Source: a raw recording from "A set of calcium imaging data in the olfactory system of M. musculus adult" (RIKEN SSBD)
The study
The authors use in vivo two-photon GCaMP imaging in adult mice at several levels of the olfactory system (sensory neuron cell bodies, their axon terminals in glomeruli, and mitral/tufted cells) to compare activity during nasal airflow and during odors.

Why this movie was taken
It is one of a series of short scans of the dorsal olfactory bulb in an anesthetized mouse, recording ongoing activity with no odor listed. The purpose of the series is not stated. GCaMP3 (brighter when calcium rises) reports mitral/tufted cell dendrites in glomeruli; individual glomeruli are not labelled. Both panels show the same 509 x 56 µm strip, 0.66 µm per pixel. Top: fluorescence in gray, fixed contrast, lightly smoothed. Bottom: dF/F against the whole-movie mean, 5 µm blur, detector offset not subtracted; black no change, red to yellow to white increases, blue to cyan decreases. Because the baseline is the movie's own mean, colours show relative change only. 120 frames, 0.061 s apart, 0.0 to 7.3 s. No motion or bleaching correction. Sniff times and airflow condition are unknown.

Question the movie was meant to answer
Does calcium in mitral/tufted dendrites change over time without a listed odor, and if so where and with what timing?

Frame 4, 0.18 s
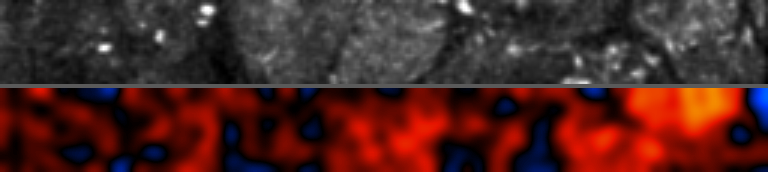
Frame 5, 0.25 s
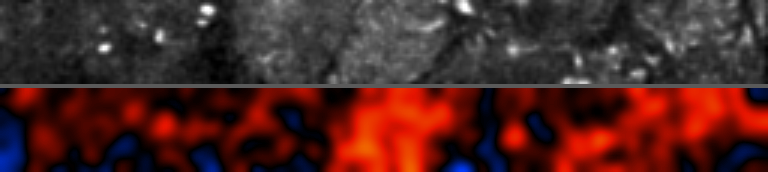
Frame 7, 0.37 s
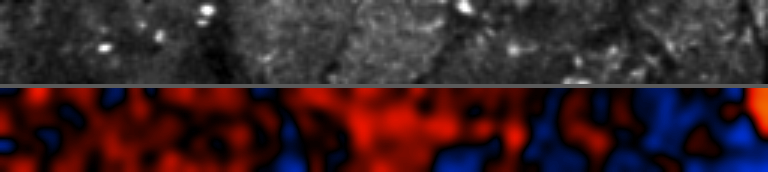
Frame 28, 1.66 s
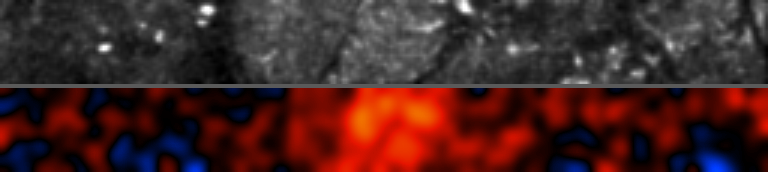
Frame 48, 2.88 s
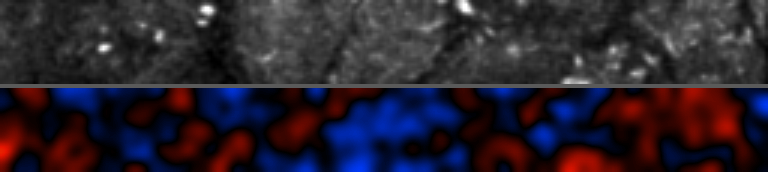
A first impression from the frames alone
Glomerulus fires at a fixed phase of a 2.9 Hz rhythm but skips cycles, with a parity slip. Seen: tuft transients peak at about 0.25, 0.98, 1.66, 2.33, 4.72, 5.40 and 6.75 s. Each starts one or two frames after a right-end rise. The kymograph shows the right-end rhythm repeating about every 0.34 s with no clear missing cycle. Gaps between transients are about 2, 2, 2, 7, 2 and 4 cycles. Inference: the odd gap of 7 argues against a simple reading in which the true breath lasts 0.68 s and the right end rises twice per breath, and against one uninterrupted period-two oscillator. Subthreshold drive on most cycles, with a refractory or inhibitory period of about two cycles, would fit. Seven events are few, and sniff times are missing.

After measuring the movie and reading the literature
One glomerulus responds strongly on alternate cycles
In a seven-second recording from one anesthetized mouse with no listed odor, one olfactory glomerulus fired seven large calcium pulses at a fixed point of a steady rhythm of nearly three per second, never on two successive cycles and mostly on every second one, while a neighbouring region rose on all 21 cycles.

Whether this glomerulus follows breathing, and what makes it skip, could not be tested: there is no respiration trace, no sensory-input recording and no second movie of it.

What is seen is clear. Output-cell dendrites at the right end rise on 21 of 21 cycles of a regular 0.345 s rhythm. The right glomerulus of the large pair gives seven large transients, just after the right-end peak, on cycles 0, 2, 4, 6, 13, 15 and 19. The reader's times and gaps are right. Four parts of the glomerulus agree at r 0.96-0.97.

The gap of seven is not silence. Weaker transients appear at the same phase on cycles 8 to 11. Treated as graded amounts, responses alternate strongly at first, level out, and alternate again with the large beats on the other parity. Lag-1 autocorrelation is -0.67 (p 0.0002), and it is significant in each half (p 0.002 and 0.046).

Several results weaken this. Without the first five cycles the lag-1 test gives p 0.074. Turning points give p 0.060. The interval test on the seven events gives 0.055. Without detrending, 3 of 8 settings fail, those with decay shorter than the 0.16-0.31 s measured. Large responses are followed by below-median ones in 6 of 6 cases above 10, but 6 of 8 above 8.

The movie's 5 µm blur and whole-movie baseline cannot create an every-other-cycle pattern in one territory, and the gray panel shows it. Simulated equal responses at these frame times do not alternate, and shifts are at most 0.25 displayed pixel. My decay correction can change the strength, not the seven events.

The right end, lower-middle tufts and left glomerulus do not alternate. A small patch at the image edge covaries with the glomerulus (rho 0.67 without the first five cycles), but its own alternation disappears without detrending (0 of 8). Movie 02 has the same rhythm and 0 of 96 alternating tiles.

The best reading is a history-dependent response that is reduced for about one cycle after a large one, not two. The parity change argues against a 0.68 s breath. Alternating airflow, or chance over 21 cycles, remains possible.

The nearest paper opened, PMC7378796, reports sniff-locked calcium averaged over cycles; cycle-by-cycle order is what would be new. The likely source paper could not be read. This is one glomerulus in one movie: a lead that longer scans with a breathing record would settle.

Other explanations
1. Alternating breath depth or airflow felt by late-phase glomeruli (0.25). For: edge patch and weakly the left glomerulus covary with T (rho 0.80 and 0.53). Against: RE and lower-middle responses do not alternate and RE intervals do not predict T (p 0.13, 0.14). RE rise on cycles 1-19 is inversely related to T (rho -0.48, p 0.036, one of many tests), which would fit this rival or inhibition. Needs a breath trace.
2. Random cycle-to-cycle excitability (0.15). For: p 0.055, 0.060 and 0.074 in the interval, turning-point and no-cycles-0-4 tests. Against: graded lag-1 and lag-2 tests.
3. Separate rhythm near 1.5 Hz in T, coupled to breathing (0.1). For: power at 1.36 and 1.63 Hz. Against: weak responses one cycle apart in the same phase window.
4. True breath of 0.68 s (0.02). Against: parity change; no RE alternation.
5. Motion, sampling, display or decay-correction artefact (0.03). Against: shifts at most 0.25 displayed pixel, simulations, gray panel agreement; the seven large events are visible without any correction.

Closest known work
Nearest: PMC7378796 (opened, passages read): sniff-locked calcium in sensory neurons and mitral/tufted cells in anesthetized and awake mice. Same: rhythm-locked glomerular calcium. Differs: averages over sniff cycles; no alternation in the passages read. Left as new: the order of large and small responses from cycle to cycle in one glomerulus.
PMC3610170 (opened, passages): anesthetized mitral/tufted imaging predicted from a sniff-triggered average scaled by sniff number; a lookup of amplitude by sniff number, not alternation; odor responses.
PMC5179112 (opened, passages): respiration gates mitral input; mentions entrained external tufted cells and decoupling at higher rates; no period-two response in passages.
PMC4254087 (opened, passages): rat mitral cells entrained to breathing; no alternation in passages.
PMC3027679 (opened, passages): nasal flow reshapes activity; its 'alternation' is beta versus gamma.
PMC8127944 and PMC6597857: opened by keyword, nothing relevant.
Searches for cycle skipping, subharmonic or every-other-sniff responses found nothing, but they cover titles and abstracts of open papers only.

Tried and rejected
Motion, duplicate frames: negligible. Sampling beat of 5.6 frames per cycle: simulated, cannot produce it. Decay masking: alternation survives at the measured decay, not at 0.08 s without detrending. Seven-event interval test alone: p 0.055. RE amplitude, troughs, intervals as predictors of T: no clear relation. Lower-middle covariation with T weakened to p 0.06 and 0.25 after detrending: dropped. Corner tile with lag-1 -0.70: tiny amplitude, opposite sign to T. Claim that the edge patch itself alternates: dropped to covariation only.

